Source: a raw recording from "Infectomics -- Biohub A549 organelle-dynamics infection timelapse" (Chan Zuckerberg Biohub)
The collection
Live A549 human lung adenocarcinoma cells carrying fluorescent reporters are filmed over time on Mantis, a combined label-free and light-sheet microscope, to record organelles during infection. With this marker there are 45 dengue fields (five wells) and 9 uninfected control fields (one well). Fields of one well can overlap, so they are not independent replicates.

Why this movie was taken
It is one of the dengue fields (MOI 5), not chosen for what it shows, and may be uneventful. Left panel, fluorescence: green is SEC61B (endoplasmic reticulum); magenta is pAL40, a viral infection reporter. From general knowledge, not the record, flavivirus sensors of this kind are anchored in the endoplasmic reticulum and are built to move into the nucleus when the viral protease cuts them. Right panel: label-free phase of the same field, one plane. There are 67 frames, 30 min apart, from 3 to 36 h after infection (taking the archive's hours post perturbation as the first frame); 0.227 µm per pixel. Fluorescence is a projection that may not span the cells' whole depth, shown at fixed contrast with gamma 0.7; the brightest parts can saturate. Bleaching, drift and focus are uncorrected.

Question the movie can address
What, if anything, happens over time to the reporter's location and brightness, the endoplasmic reticulum and the cells' shape and number?

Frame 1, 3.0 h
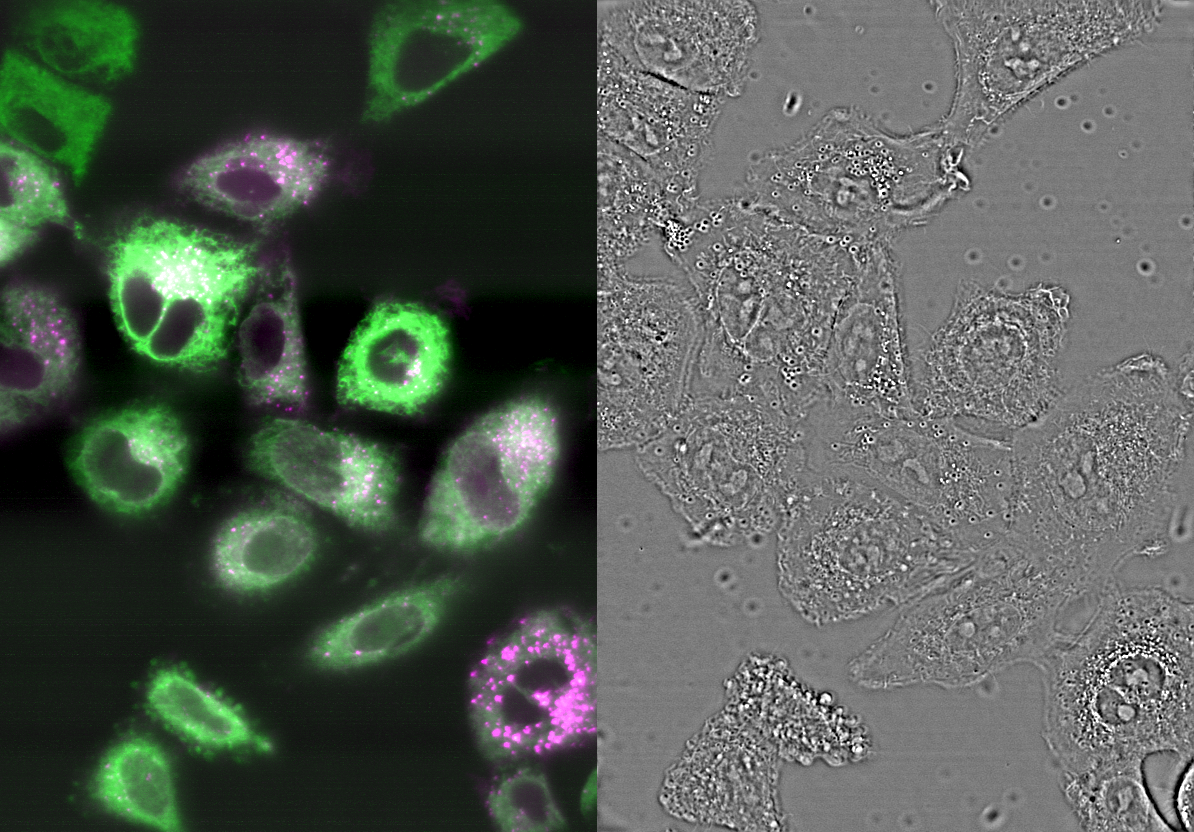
These A549 lung cancer cells have been with dengue virus for about 3 h, and none shows clear nuclear accumulation of the infection reporter. SEC61B, part of the translocon through which new proteins enter the endoplasmic reticulum (ER), outlines the nuclear envelope, a dense perinuclear ER and, in the brightest cells, a lacy peripheral network. Dengue uses this same organelle: in other work, its genome is translated there into a polyprotein, the NS2B-NS3 protease cuts it, and ER membranes are remodelled into replication sites.

The pAL40 reporter probably sits on the ER until that protease releases it toward the nucleus. Here it lies in the cytoplasm, partly diffuse over the ER and partly in puncta, often clustered beside the nucleus, while most nuclei remain dark. The faint haze over some nuclei probably comes from ER above or below them. The puncta could be reporter in lysosomes or aggregates and are not evidence of infection: uninfected cells of this collection carry them too.

Expression differs widely: one cell carries large, intense reporter puncta, others almost none, and a few SEC61B-positive cells have so little reporter that they could hardly reveal infection. Each cell must be judged against its own start. Most cells are spread and attached, two (the ER-bright cell and the puncta-rich one) have paired nuclei, and two neighbours are granular with knobbly edges, perhaps already stressed.

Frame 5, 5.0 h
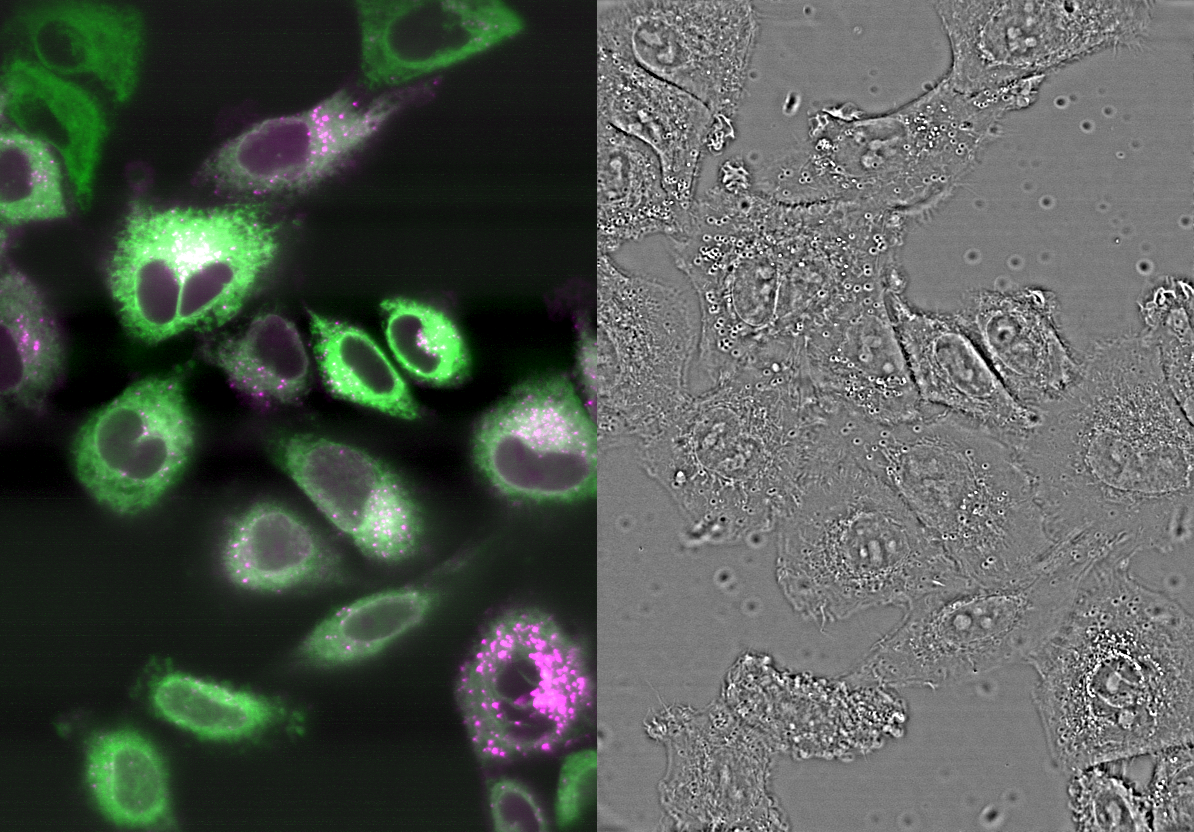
One cell completes mitosis within about an hour, so the first couple of hours of observation bring cell-cycle activity rather than a visible infection response. The cell with a bright ER ring rounds up by 3.5 h, its SEC61B-labelled ER packed around a small dark centre that probably holds the chromosomes and spindle. By 4.0 h two daughters lie side by side. Their ER closes around small nuclei that enlarge by 5.0 h as the daughters flatten, consistent with nuclear envelope re-formation and chromatin decondensation.

Both daughters inherit reporter puncta, yet their new nuclei stay dark. Since mitosis normally opens the nucleus to the cytoplasm, this suggests that little cleaved, nucleus-targeted pAL40 was available.

Elsewhere nuclei show no sustained gain in reporter. One neighbour's nucleus becomes kidney-shaped around its puncta-rich perinuclear region, perhaps pressed by crowded organelles as the cell moves. The two granular cells remain attached, so they are not obviously dying.

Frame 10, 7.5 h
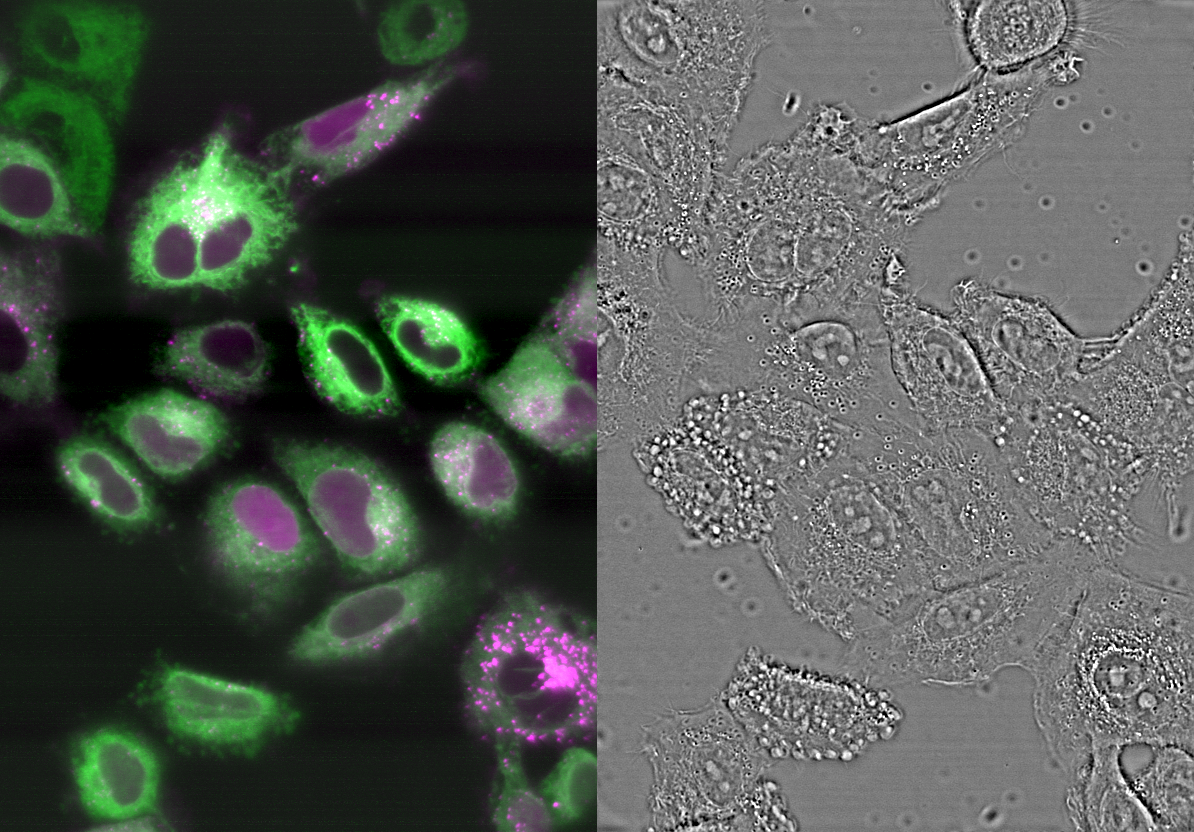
One cell now shows the first convincing nuclear gain of pAL40. Its nucleus, no brighter than the surrounding ER at 5.0 h, brightens from about 6.0 h and roughly doubles by 7.5 h, until it clearly exceeds the cytoplasm. This is consistent with NS2B-NS3 releasing ER-anchored reporter for nuclear import, though without another viral marker, infection-independent cleavage remains possible. Its cytoplasmic puncta fade too, but that is weak evidence, because puncta also thin with time in uninfected cells. The elongated cell bordering the open space gains nuclear signal more modestly, while most nuclei change little. Such asynchrony could reflect differences in virus entry, translation or reporter expression. The ER stays intact in the responding cell.

Division continues: a cell with an indented nucleus and few puncta rounds by 5.5 h, and the cell with the kidney-shaped nucleus and puncta-rich centre by 6.0 h; both have two daughters by 6.5 h. Another cell has rounded by 7.5 h, probably entering mitosis. The respreading daughters have beaded, bleb-like edges, which recede in one pair, so the knobbly surface I earlier called possible stress may instead follow division.

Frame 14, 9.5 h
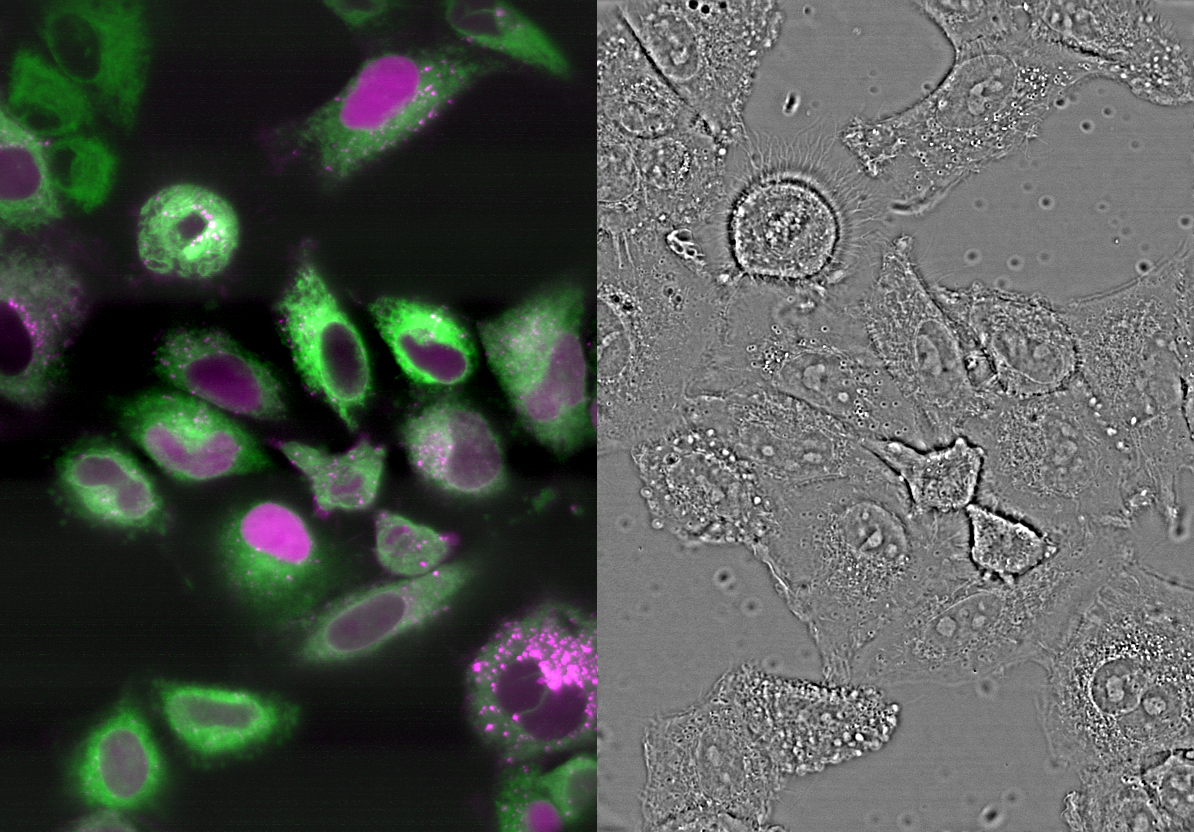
Nuclear pAL40 accumulation strengthens in a second cell: the elongated cell beside the open space goes from modest enrichment at 7.5 h to a nucleus far brighter than its cytoplasm by 9.5 h. The first responder's nucleus also brightens further, to nearly twice its 7.5 h level. Two similar time courses fit progressive protease release and import, though infection-independent cleavage remains possible. A few other nuclei gain slightly, but the puncta-rich cell's nuclei stay dark, so abundant reporter alone does not produce the shift. Puncta thin in the second responder, as they do with time in uninfected cells, so the nuclear rise is the informative change. ER shows no clear collapse in either responder.

Mitosis continues alongside this. The first responder's neighbour has mild nuclear signal at 8.5 h; at 9.0 h that signal has spread into the cytoplasm around a dark, ring-like chromosome region, as expected when soluble reporter escapes through a broken-down nuclear envelope. Two angular daughters follow by 9.5 h. The binucleate ER-bright cell rounds between 9.0 and 9.5 h, leaving retraction fibres and one ER-free centre, so both chromosome sets have probably entered a shared mitosis. Two further cells divide near the field's edge.

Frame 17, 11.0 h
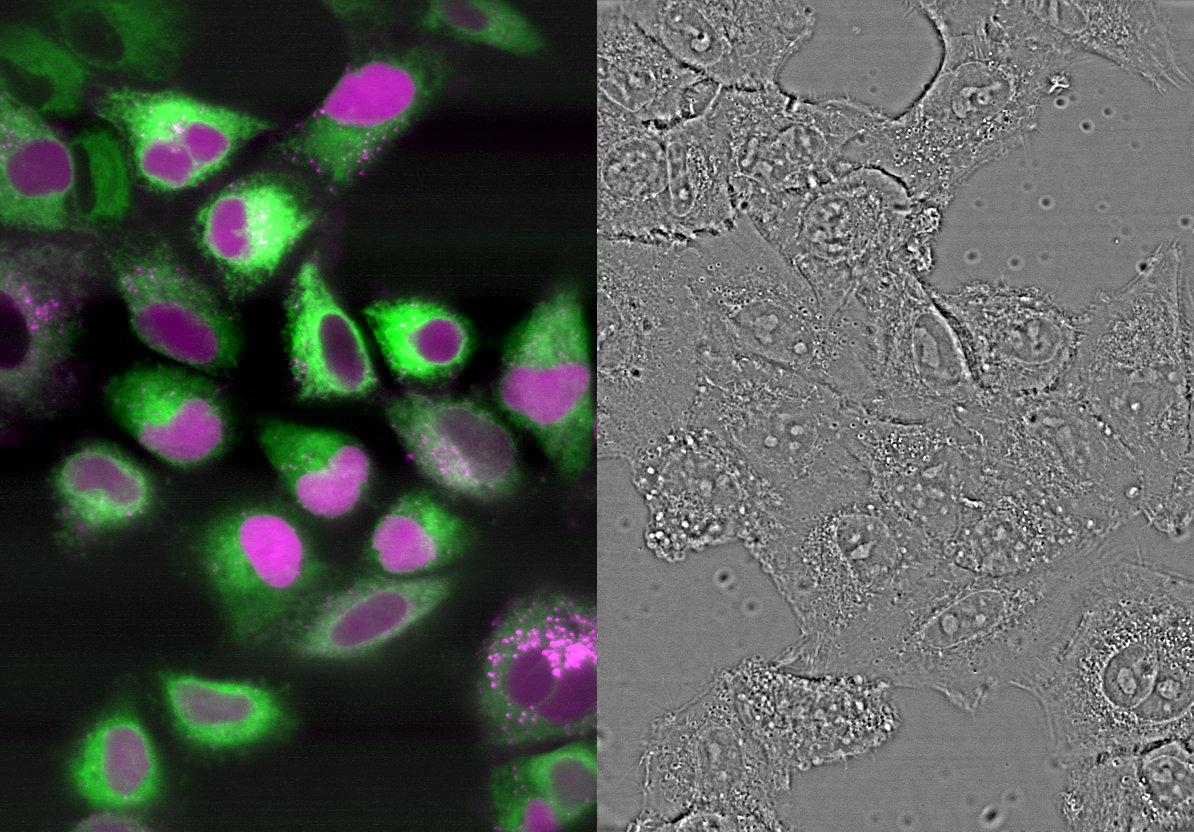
Nuclear pAL40 is now spreading to more cells, by two routes with different speeds. The daughters of the first responder's neighbour have dim nuclei at 9.5 h but bright ones by 10.0 h, with little further rise. This abrupt step fits rapid re-import of soluble reporter once the nuclear envelopes re-formed, so it need not mark a burst of new cleavage. In contrast, a cell with a deeply indented nucleus and one at the open space's far edge gain signal gradually without dividing, as continuing NS2B-NS3 cleavage would predict, though their infection is unconfirmed. The puncta-rich cell's nuclei remain comparatively dark.

The rounded binucleate cell divides into two daughters by 10.0 h. By 11.0 h one has two nuclear bodies, or two lobes, and the other a notched nucleus, probably reflecting uneven nuclear reassembly after a shared mitosis. Both accumulate moderate nuclear reporter while keeping puncta. ER is dense beside several nuclei, but less reporter-rich cells show this too, so it is not evidence of viral remodelling.

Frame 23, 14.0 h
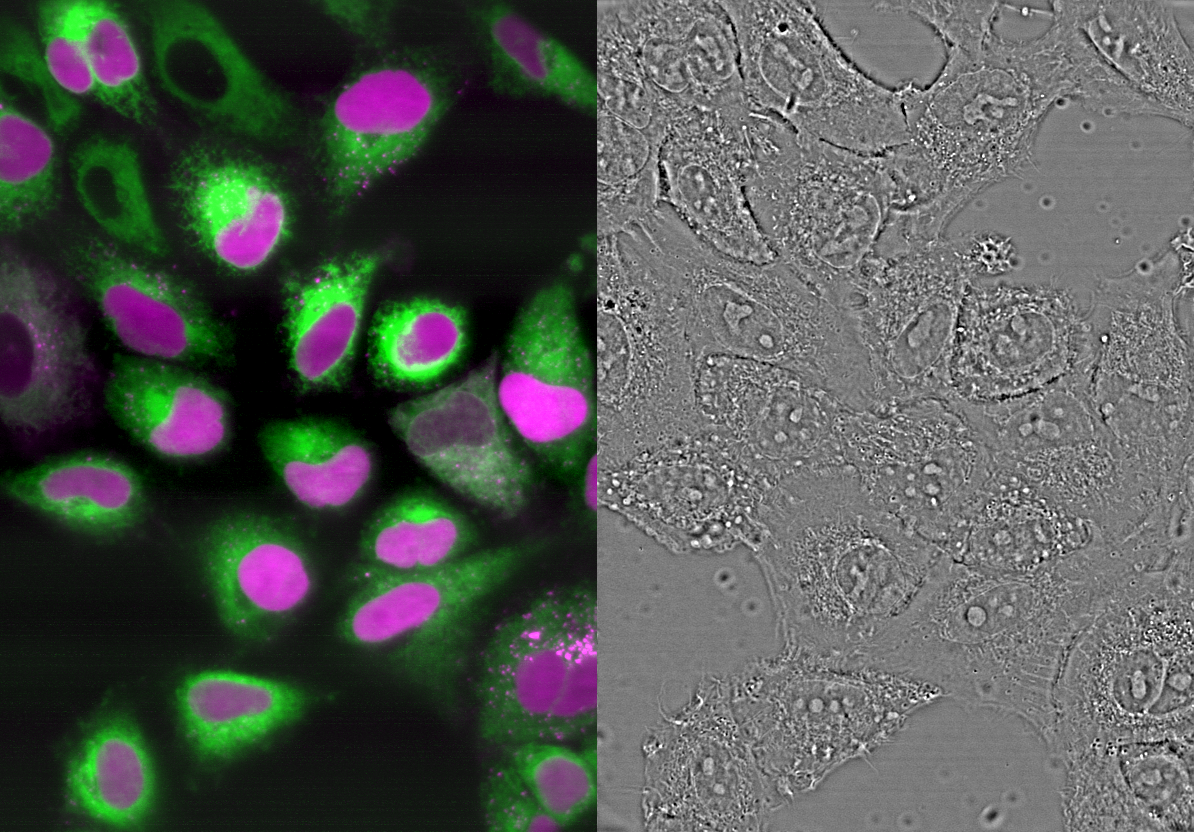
Nuclear pAL40 accumulation becomes the common state, and no mitosis is visible, so cleavage and import rather than re-import after division best explain these gains. In other dengue-infected cells a reporter of the same design began to enter nuclei at about 12 h [PMC12336820], close to the bulk of this field. The elongated cell beneath the first responder shifts most, its nucleus going from dim to brighter than its cytoplasm by about 13 h. The two neighbouring ER-bright cells and a granular cell gain more gradually. The puncta-rich cell now joins them: its nuclei roughly double between 11 and 14 h, so it was slow rather than unresponsive. Its puncta thin, but puncta thin just as much in uninfected fields, so that loss need not feed the nucleus.

One neighbour's nucleus stays dim while its reporter remains over the ER, and nuclei in the uninfected fields stay dark at this hour, so the rise is not simply an imaging change. That cell may be uninfected or slower, and infection is still unconfirmed in all.

SEC61B still marks intact nuclear envelopes and peripheral ER. The notched daughter's nucleus stays indented against its dense ER, while its sister clearly retains two nuclear bodies. Two granular cells spread again, arguing against early death.

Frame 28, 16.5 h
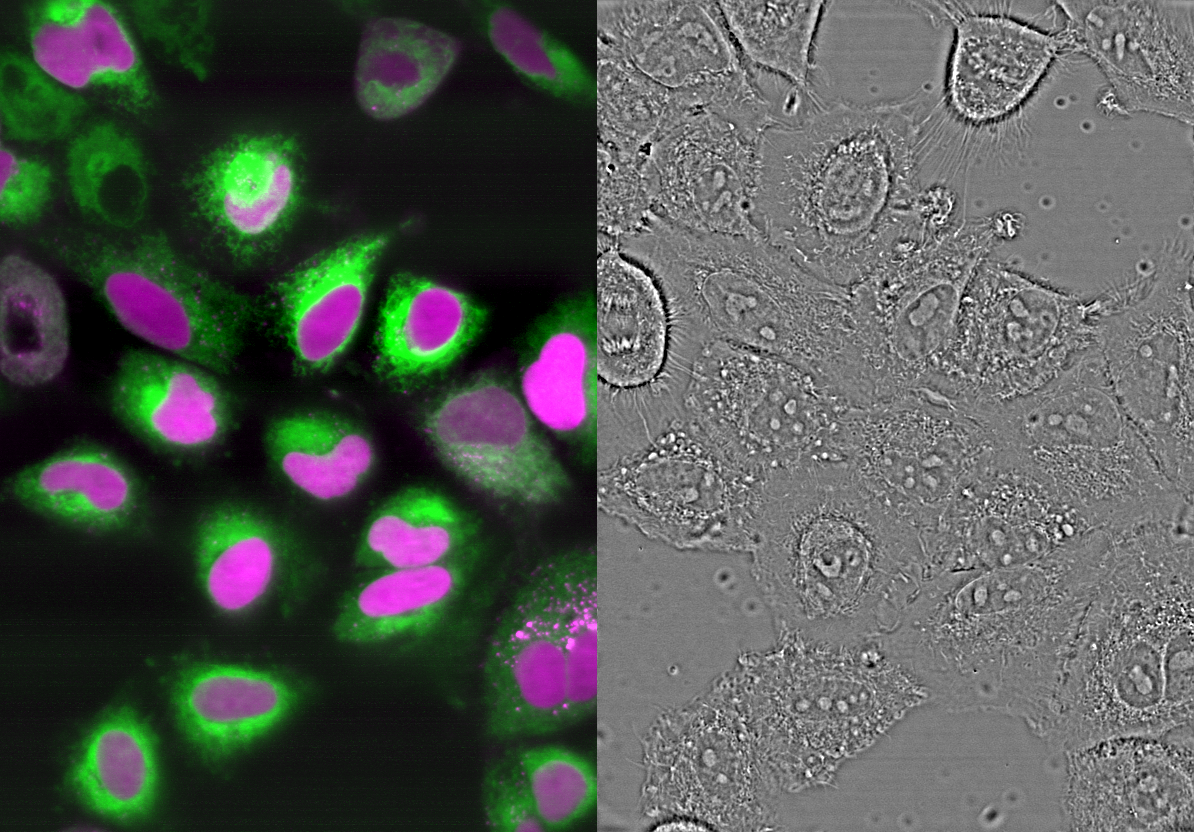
Several cells re-enter mitosis, so nuclear pAL40, and whatever drives it, has not blocked the cell cycle. The elongated second responder beside the open space keeps a bright nucleus through 16.0 h. By 16.5 h it has rounded on retraction fibres, with reporter spread through the cytoplasm around a dark centre, probably the condensed chromosomes. This abrupt loss is best read as soluble reporter escaping at nuclear envelope breakdown, not reversal of cleavage. A puncta-bearing neighbour across the field, whose nucleus stayed dim, rounds at the same time.

Elsewhere the accumulation persists. The dim-nucleus cell I used as a contrast now gains slight nuclear signal while much reporter stays over its ER, suggesting a slow responder.

In the notched daughter of the binucleate cell, the juxtanuclear ER compacts into a rounded mass and the reporter-filled nucleus appears as a crescent around it. In other work, perinuclear ER signal rises with dengue infection [PMC9640912], so virus-induced remodelling is possible. But this notch dates from a shared mitosis, indented nuclei also occur in the uninfected fields, and crowding around the centrosome or ER overlying the nucleus could look the same. Other cells keep extended ER and normal spreading.

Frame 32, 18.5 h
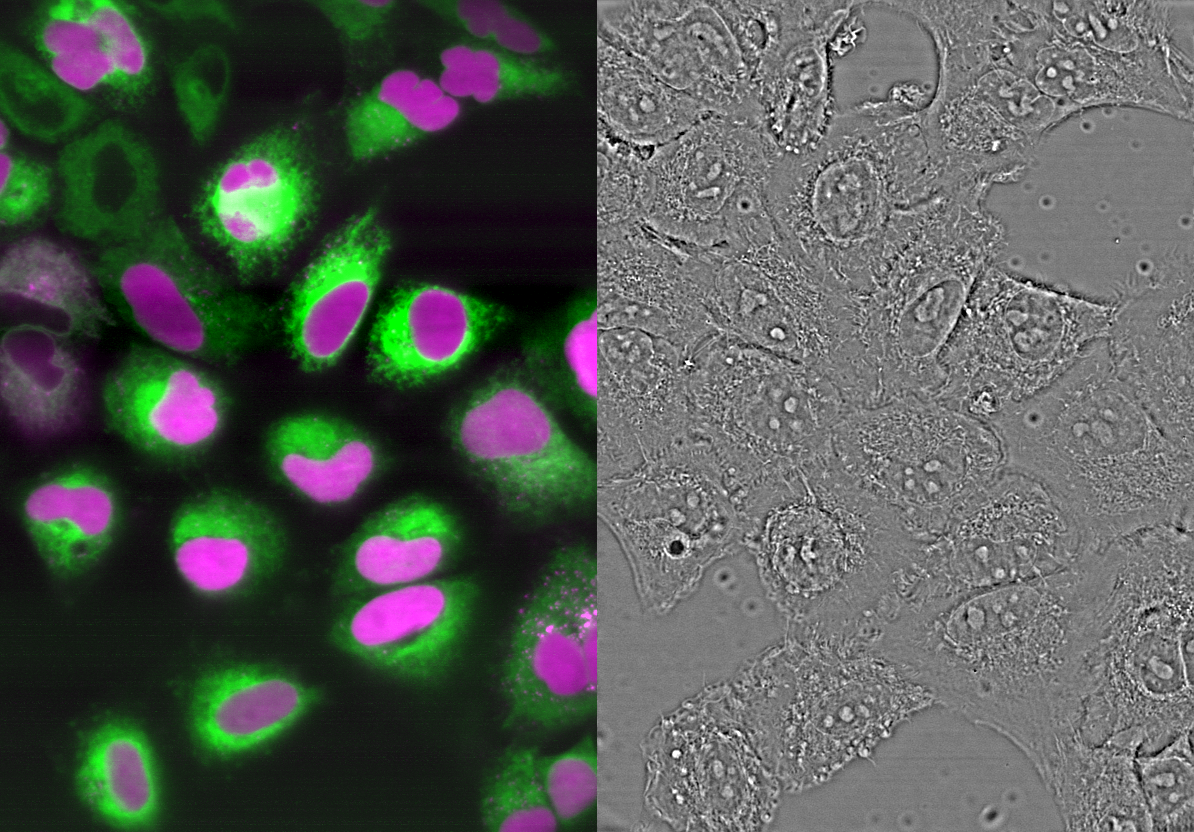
The two mitoses finish with opposite outcomes, giving an internal test of the reporter. By 17.0 h both cells have divided. In the pair at the open space's edge, daughters of the second responder, nuclei already hold bright pAL40, which supports the earlier reading that soluble, import-competent reporter escaped at envelope breakdown and was quickly re-imported. The other pair keeps dark nuclei through 18.5 h with reporter still in the cytoplasm, so division alone does not load the nucleus; little reporter had probably been cleaved there. The former contrast cell is now clearly a slow responder: its nucleus brightens steadily as its ER-associated reporter fades.

Nuclei also deform in several responders. One flattens against its dense ER by 17.0 h, another becomes notched, and the re-imported pair becomes lobed. In the notched daughter of the binucleate cell, nuclear signal now flanks a bright ER mass, yet phase shows one oval outline, so a folded or ER-covered nucleus is likelier than fragmentation. Expanding perinuclear ER, perhaps virus-remodelled, could press on nuclei, but crowding or post-mitotic reassembly could contribute.

